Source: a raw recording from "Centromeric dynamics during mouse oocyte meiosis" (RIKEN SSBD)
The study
Confocal time-lapses of living mouse oocytes in meiosis, concerned with SUMO, PIAS ligases, Sgo2 and PP2A at centromeres, and with centromeric cohesion.

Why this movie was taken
It is one of several recordings of oocytes expressing mNeonGreen-PIAS1(dn), the dominant-negative C350S form of this SUMO ligase. Others in the set express mNeonGreen-CENP-C, possibly for comparison, though the record does not say so. Green is the PIAS1(dn) fusion; magenta is H2B-mCherry (chromosomes). One fluorescence panel, no transmitted light. Each frame is a maximum projection of 10 planes 2.7 µm apart, so depth is lost. Field 30 µm, 0.068 µm per pixel; a whole oocyte does not fit. 45 frames, about 20.1 min apart, 0 to 882.5 min; the stage at time 0 and any treatment time are not recorded. Jumps of the whole field are probably the microscope re-centring. Smoothed, gamma 0.8, one fixed contrast per channel, so a weak channel can show mostly background; bleaching is uncorrected. It was not chosen for its content and may be uneventful.

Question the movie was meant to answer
Where is the PIAS1(dn) fusion over time, and how do the chromosomes behave in an oocyte expressing it?

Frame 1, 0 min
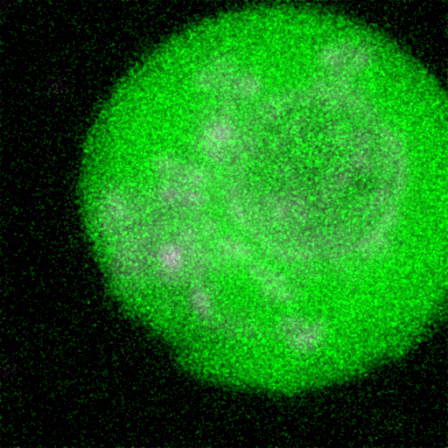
This is a mouse oocyte still in prophase I, with its nucleus, the germinal vesicle, intact; one frame cannot show whether arrest still holds or maturation has already been triggered. The PIAS1(dn) fusion fills a sharply bounded sphere about 26 µm across, the size of a germinal vesicle rather than a whole oocyte, and is nearly absent from the cytoplasm around it. The ligase has therefore been imported and retained, as expected for a nuclear SUMO ligase. It is diffuse, with no clear centromeric foci, though a bright nucleoplasmic pool could hide them.

H2B-mCherry marks decondensed bivalents as faint patches through the nucleoplasm and a partial rim around a rounder, dimmer region about 11 µm wide, probably the nucleolus, which seems to hold less fusion. Chromatin partly surrounds it, but a projection cannot settle the configuration.

Normally, Cdk1 activation breaks down the envelope, chromosomes condense, and a spindle aligns the bivalents. Separase then cleaves arm cohesin, while Sgo2–PP2A protects centromeric cohesin so sister chromatids stay together until meiosis II. PIAS ligases attach SUMO to target proteins; the C350S mutant should lack that activity and compete with the endogenous enzyme. The test is where it goes once the envelope opens, and whether chromosomes condense, align and separate normally.

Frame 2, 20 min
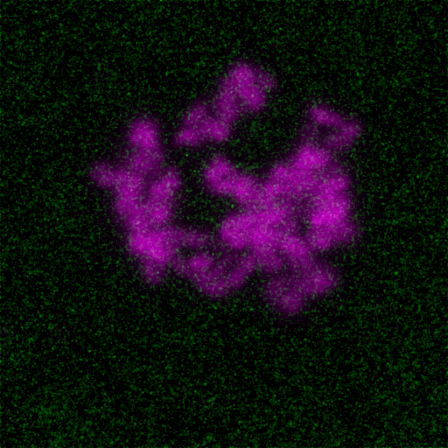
The oocyte has resumed meiosis: its nuclear envelope broke down within this 20-min interval. The sharply bounded PIAS1(dn) pool is gone, leaving only a faint, nearly even haze, roughly fifteen- to twentyfold dimmer than the nucleus was. Release into the cytoplasm could explain most of this loss, since a 26 µm nucleus emptying into an oocyte of typical size (about 75–80 µm) would dilute the fusion roughly 25-fold; degradation cannot be excluded. The fusion is no brighter on the chromosomes than beside them and forms no centromeric foci, so any bound fraction is small or hidden in noise.

The bivalents have condensed into thick, bright H2B-mCherry strands, probably through Cdk1-driven condensin activity, and the perinucleolar rim is no longer recognisable. They form an irregular cluster about 18 µm across, smaller than the former nucleus, with no metaphase plate. PIAS1(dn) expression has therefore not blocked envelope breakdown or visible condensation.

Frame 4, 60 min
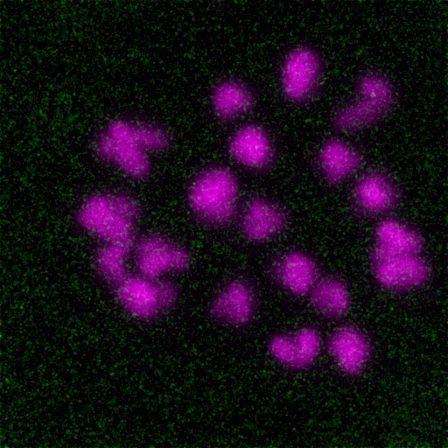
The oocyte is in early prometaphase I, and its chromosomes have compacted and come apart into separate units. The thick, tangled strands have become roughly 20 rounded or bent H2B-mCherry bodies, most about 2.5–3 µm across. Some overlap, but this fits the 20 bivalents of a mouse oocyte better than 40 univalents, so homologues are probably still linked by chiasmata and arm cohesin. Most of the change happened by 40 min, probably through continued condensin action.

The bivalents have also spread from about 18 to 22–24 µm, with none lined up on a plate. In other mouse oocytes, a growing microtubule ball pushes chromosomes out to its surface before they align. That could explain the spread here, but the spindle is unlabelled and the projection hides depth.

PIAS1(dn) remains a faint haze without reproducible centromeric foci; a lone speck over one bivalent could be noise. Its expression has not prevented the bivalents from individualising.

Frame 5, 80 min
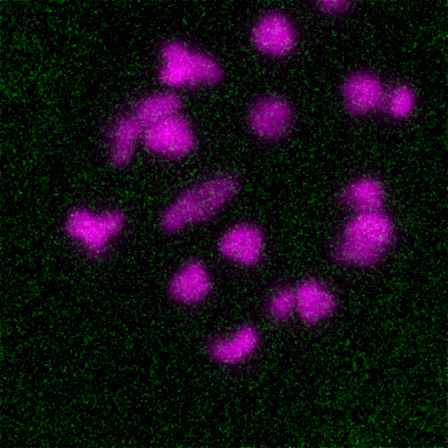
The oocyte remains in early prometaphase I: its bivalents are still being rearranged but have not begun to congress. They stay scattered over at least 24 µm, with one cut off at the field edge, and form neither a belt nor a plate. Their relative positions have changed too much to trace most of them across 20 min, so they are moving individually as well as with any shift of the whole group. Growing microtubules probably drive this, though none are labelled.

One bivalent now appears as a rod about 6 µm long, dimmer than its compact neighbours. It may be lying side-on or be stretched by early microtubule forces; two overlapping bivalents are also possible. One such shape is not evidence of biorientation, which in other mouse oocytes takes hours to stabilise. About 17–19 bodies can be distinguished, and overlap or the limits of the imaged volume could account for the rest.

PIAS1(dn) remains a faint haze, with no reproducible centromeric foci.

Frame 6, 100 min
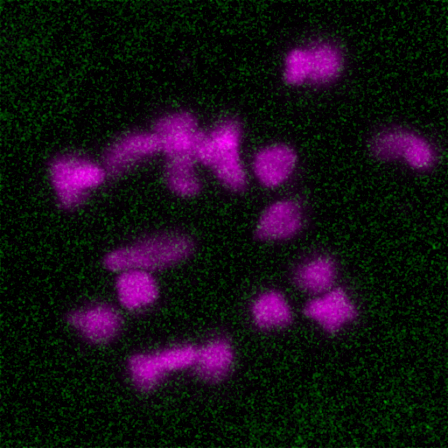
The oocyte is still in early prometaphase I, and its bivalents keep moving without congressing. They cover about 26 by 23 µm, slightly more than the minimum seen at 80 min, although the whole group is now inside the field, so this is not clear evidence of further spreading. Several now overlap or touch in an arc-like row about 13 µm long, and two or three more lie in a shorter row on the opposite side of the group. These rows could be bivalents gathering along the surface of an unlabelled microtubule mass, or chance superposition in the projection. They are not a plate.

A dim rod about 6 µm long is again present near the middle. If it is the same bivalent, its persistence favours a lengthened or side-on chromosome over brief overlap, but does not show biorientation.

PIAS1(dn) stays a faint haze without centromeric foci, so chromosome movement continues with no detectable accumulation of the fusion on the bivalents.

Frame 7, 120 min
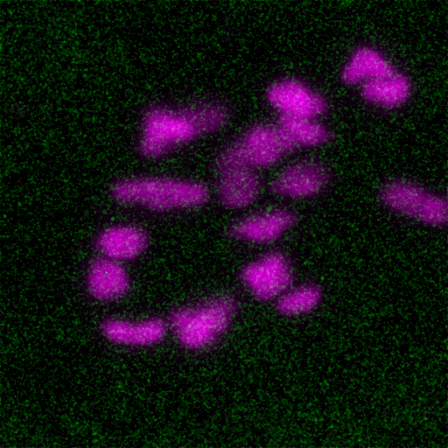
The oocyte remains in early prometaphase I, but its bivalents may be drawing together and starting to come under directed force. Leaving out the pair and the single bivalent lying apart, the main group has narrowed from about 21 to 16 µm while its other dimension stays near 18 µm. Rotation in depth could also produce this, and the outliers have not joined.

Several bivalents, including the recurring rod (now about 6.5 µm), are elongated with long axes roughly parallel. Microtubules pulling homologous kinetochores along an emerging spindle axis could cause this, but so could bivalents turning side-on. It is not evidence of stable biorientation.

Unlike at 80 min, several neighbours can be tentatively matched, suggesting more ordered movement. The bivalents still surround a chromosome-poor space about 7 µm wide, possibly occupied by the unlabelled microtubule mass, with no plate formed. PIAS1(dn) remains a faint haze without centromeric foci.

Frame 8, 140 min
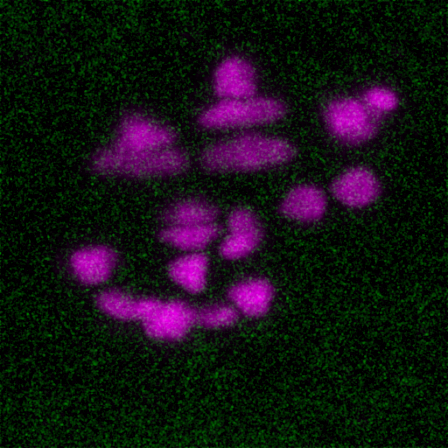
Several bivalents are probably now being pulled lengthwise, while the set as a whole still has not congressed, so this remains prometaphase I. At 120 min one rod stood out; now three are about 6 µm long and nearly parallel, with shorter elongated bivalents nearby sharing their direction. Similar alignment in several chromosomes makes chance overlap less likely, and fits microtubules pulling homologous kinetochores apart along an emerging spindle axis while chiasmata resist. Many other bivalents remain round, so they are either not yet stretched or seen end-on, and stable biorientation is not shown.

The group still spans about 22 by 19 µm, including four bivalents lying to one side, so the narrowing suggested at 120 min has not clearly continued. Bivalents now overlie the earlier 7 µm chromosome-poor space. In other mouse oocytes, meiosis I chromosomes invade the central space before the plate forms (PMC6680117), so this could be the start of that step, although here they may simply lie above or below it.

PIAS1(dn) stays a faint haze without centromeric foci.

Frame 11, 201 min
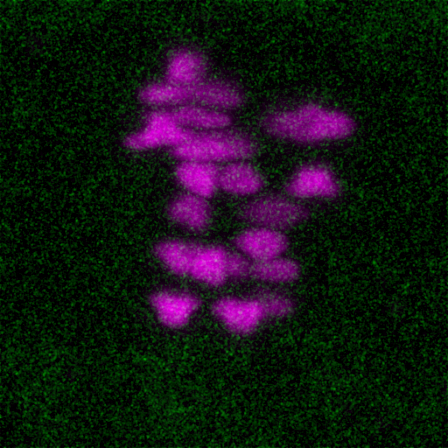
The bivalents have begun to gather into a loose belt, which is the clearest sign so far of congression in prometaphase I. Through 181 min they still spanned about 22 µm along the shared axis of the stretched bivalents; by 201 min that span is about 16 µm, or 12–13 µm without two outliers. The perpendicular span stays near 19 µm, so the chromosomes have narrowed mainly along the direction in which they are stretched. That is what an emerging bipolar spindle would produce, with its axis parallel to the rods and bivalents moving toward its middle.

The rods remain about 5–6 µm long, and several shorter bivalents lie the same way, which strengthens the case for opposing pulls on homologous kinetochores. Still, the narrowing came within a single interval, and rotation of the spindle could contribute; similar narrowing at 120 min did not last. The belt is ragged, not yet a metaphase plate.

PIAS1(dn) remains a haze without centromeric foci, and its expression has not prevented this organisation.

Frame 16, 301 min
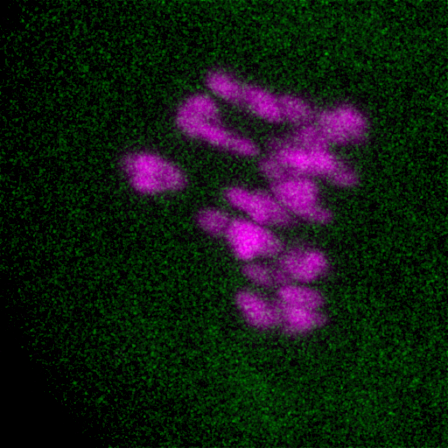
The oocyte is still in prometaphase I, with bipolar force on its bivalents but unstable congression. The belt at 201 min did not last: by 241 min the bivalents had scattered to about 24 µm along the stretch axis, then they regathered, leaving an uneven belt at 301 min, about 6 µm wide at one end and 11 µm at the other. A bivalent lay outside on one side at 281 min and on the opposite side at 301 min, so some probably still lose and remake attachments, as in other mouse oocytes, where error correction takes hours.

The rods stay mutually parallel while their shared direction turns by roughly 20–25°, suggesting the unlabelled spindle, or the whole oocyte, rotated. No separated homologue sets appear, so anaphase has not begun.

The PIAS1(dn) haze has been climbing steadily and is now more than twice as bright as at 80 min, while H2B-mCherry has hardly changed, so the cytoplasm is probably gaining fusion, perhaps by continued translation. The channel goes dark beyond the oocyte edge, now in view, so the haze is largely cytoplasmic signal; autofluorescence may add a constant part. Centromeric foci remain absent.

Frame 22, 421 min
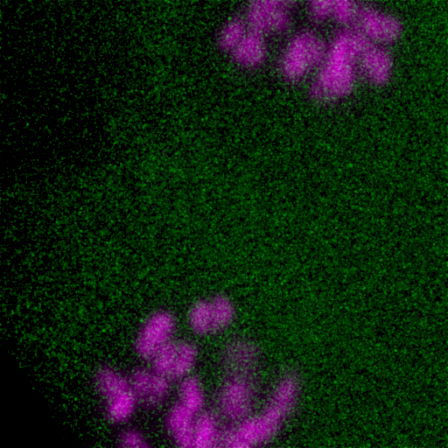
The oocyte has entered anaphase I: its chromosomes have split into two sets between 401 and 421 min, about 400 min after envelope breakdown. That is early beside the roughly 4 h of congression and 4 h of metaphase reported for mouse meiosis I (PMC6680117), and beside two companion oocytes with this fusion (about 8 h) and one with CENP-C (nearly 10 h). The gap is about 13 µm and lies roughly along the rods, confirming that they marked the spindle axis. APC/C has presumably activated separase, which cleaved arm cohesin and released the homologues.

From 301 to 361 min the rods' direction turned by about another 70° and the belt opened into an array about 17–18 µm across, in which about 20 bivalents can be told apart, probably because the spindle turned and tilted. The array tightened to about 15.5 µm by 401 min, with two rounded bivalents still to one side. No tight plate appeared, so anaphase may have begun with incomplete alignment, which mouse meiosis I tolerates for a few bivalents (PMC3898714); an oblique view is also possible.

No laggards are visible in the gap, and some bodies look two-lobed, as dyads with protected centromeric cohesion would. Both sets are cut off, so segregation cannot be scored. PIAS1(dn) haze keeps rising but stays diffuse, and has not blocked homologue separation.

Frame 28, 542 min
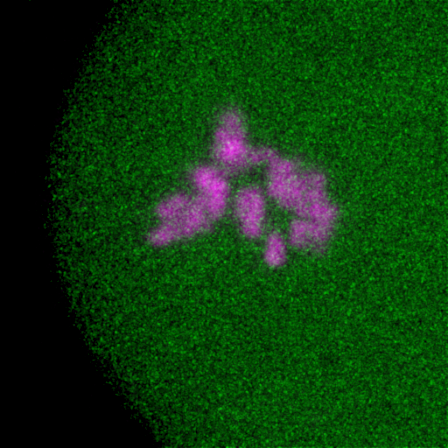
The oocyte has completed meiosis I and moved straight into meiosis II: the chromosomes it kept have left their telophase clump and are now in prometaphase II. By 441 min the two sets lay more than 20 µm apart across a band poor in fusion, probably the division cleft. At 521 min a chromatin mass outside the oocyte's curved edge is almost certainly the first polar body.

The retained set packed into one bright mass about 9–10 µm long at 441–461 min, loosened by 481 min and scattered into separate bodies by 501 min, without forming a nucleus. This 80–100 min from anaphase matches the two 40-min steps reported in other mouse oocytes (PMC6680117). The set now spans about 13 by 11 µm with no plate, presumably while an unlabelled second spindle assembles. Many bodies could be dyads, but a small isolated one at 501 min and another at 521 min carry only about half the H2B signal of a larger isolated body at 521 min. They could be single chromatids or dyads of the smallest chromosomes, so centromeric cohesion cannot be judged.

PIAS1(dn) does not concentrate on the chromosomes in late anaphase, telophase or after scattering. Its cytoplasmic haze has risen by about two-thirds since 421 min, probably by new synthesis, since H2B-mCherry brightness per chromosome area has not risen with it.

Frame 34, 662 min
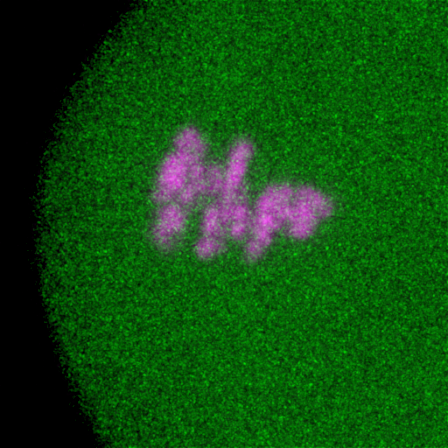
The oocyte is in prometaphase II, and a second bipolar spindle is probably forming and drawing the retained chromosomes toward its middle. From 562 min several chromosomes are slender rods lying roughly parallel, and they stay so as their shared direction turns by about 20°, so the spindle or oocyte probably rotated. The set has stayed about 12–13 µm long but narrowed along the rods from about 10 µm at 602 min to 7 µm at 642 min, then widened to about 9 µm now: a ragged belt, not a stable plate. Congression is slow: 160 min have passed since the chromosomes separated, against 70 ± 20 min reported for mouse meiosis II (PMC6680117). The rods run roughly parallel to the nearest cortex, as a mouse meiosis II spindle axis usually does.

Such rods could be dyads whose sister chromatids, joined only at the centromere, are pulled toward opposite poles. This would favour retained cohesion in at least some, but chromatids lying end to end could look the same. No two sets have separated, so anaphase II has not begun. PIAS1(dn) remains diffuse, still brightening slowly, without clear centromeric foci.

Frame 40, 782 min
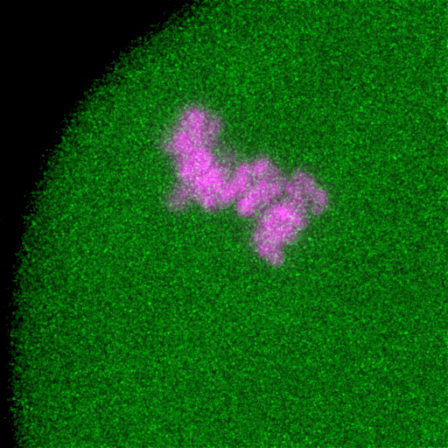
The oocyte is still in prometaphase II, but its retained chromosomes are drawing into a narrower belt, presumably on the unlabelled second spindle. The middle of the belt first widened to about 11 µm along the rods at 682 min, then narrowed over several successive frames to about 4 µm now, while its length stayed near 12 µm. This sustained change is stronger evidence of congression than the brief narrowing at 642 min. Both ends remain broader and bent, so alignment is incomplete about 280 min after the chromosomes separated, roughly four times the usual congression time (PMC6680117). The belt has turned by roughly 30°, but one end still points to the nearest cortex, as expected with a spindle axis parallel to the cortex.

Sister centromeres held together can balance opposing pulls, so a narrowing belt fits some dyads with preserved cohesion. The delay also fits a few single chromatids or attachments that stay unstable, and overlap hides which applies. No two sets have separated, so anaphase II has not begun. PIAS1(dn) remains evenly diffuse, with no dip beside the belt and no clear foci.

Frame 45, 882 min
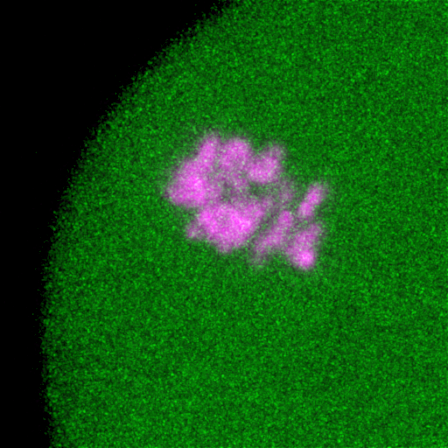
The oocyte remains in meiosis II, and its chromosomes have not held a stable plate. By 802 min the bent ends had drawn into a straighter belt. Rods then projected from it at 822 min, one lay clearly to one side at 842 min, and after partial regathering the set is now about 11 by 8 µm, in a loose ring around a small chromosome-poor space. This is about 380 min after the chromosomes separated, when in other mouse oocytes a compact metaphase II plate has long formed (PMC6680117).

A plate tilted toward the viewer could look like this, as could chromosomes losing and remaking attachments. Rods still lie along the inferred spindle axis, so bipolar pulling probably continues. Weakened centromeric cohesion would also destabilise alignment, but slender bodies about 2.5 µm long could be dyads or single chromatids. Nor have two complete sets separated, so anaphase II is not shown.

PIAS1(dn) ends diffuse, its brightness levelling off from about 800 min, without clear centromeric foci; its expression allowed homologue separation and polar body formation, but sister cohesion remains unresolved.

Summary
A mouse oocyte resumes meiosis by breaking down its nucleus, condensing its bivalents and aligning them on a spindle, here unlabelled and inferred from chromosome movement. At 0 min PIAS1(dn) filled the germinal vesicle. By 20 min the envelope had broken down, the fusion had become a faint haze and the chromosomes had condensed; by 60 min they were about 20 separate bodies, probably bivalents. They moved without congressing until about 120–140 min, when several became parallel rods, probably pulled from opposite poles. A loose belt at 201 min scattered by 241 min, partly re-formed by 301 min, and was seen as an open array at 321–361 min after the spindle apparently turned.

Homologues separated between 401 and 421 min, presumably after separase cleaved arm cohesin, and a polar body was visible by 521 min. The retained chromosomes clumped at 441–461 min, then scattered by 501 min without forming a nucleus. They narrowed into a belt only by 782–802 min, rods then projected from it, and the movie ended with a ragged ring at 882 min. No complete anaphase II was seen. The cytoplasmic haze of fusion rose steadily from about 80 min and levelled off near 800 min.

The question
The movie answers this partly. PIAS1(dn) location is clear at low resolution: it is nuclear before envelope breakdown (0 min), then diffuse, mostly cytoplasmic (20–882 min). It is no brighter on the chromosomes than around them and shows no reproducible centromeric foci, including in late anaphase and telophase (421–481 min), although CENP-C foci are obvious in companion oocytes. A small bound pool could still be hidden by the bright nucleoplasm or later noise. The chromosomes condensed (20–60 min), came under apparent bipolar tension (140–201 min), separated homologues (421 min) and entered meiosis II (501–542 min), so the fusion did not block these steps in this oocyte. Alignment in meiosis II was slow and did not last. Sister cohesion is unresolved because dyads and single chromatids cannot be distinguished reliably in projection (542, 882 min). The CENP-C oocytes are not a matched wild-type PIAS1 control, and nothing here reports endogenous PIAS activity, so no effect can be attributed to the fusion.

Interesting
1. Chromosomes took about 280–300 min to form a belt in meiosis II and then lost it, against 70 ± 20 min for congression in other mouse oocytes (PMC6680117). Unstable attachments or weakened centromeric cohesion could do this; a tilted plate could explain the final ring but less easily the long delay. Two small bodies at 501–521 min held about half the H2B signal of a larger isolated body, as single chromatids or very small dyads would. Confidence is moderate for the delay, low for its cause. Labelled kinetochores and microtubules, finer z-sections, chromosome spreads at the end and wild-type PIAS1 controls would separate these.

2. Homologues separated at 421 min without a tight plate in the preceding frames, about 400 min after envelope breakdown and earlier than in the three companion oocytes seen to divide (about 8 to 10 h). The checkpoint may have tolerated incomplete alignment, although an oblique view is possible and so few oocytes may only show normal variation. Confidence is low to moderate. Three-dimensional kinetochore tracking with a Mad2 or securin reporter, followed by chromosome counts in both products, would test it.

3. The diffuse PIAS1(dn) haze rose roughly eight- to ninefold between 40–80 and 800 min on this movie's scale, and rose similarly in two other oocytes with the fusion. H2B-mCherry on the chromosomes rose far less, so imaging nearer the cortex is unlikely to explain it all. Translation of remaining mRNA, if mRNA was injected, or slower degradation is more likely. Confidence in the rise is high, in its cause moderate. Whole-oocyte quantification, cycloheximide and an uninjected oocyte for autofluorescence would test it.

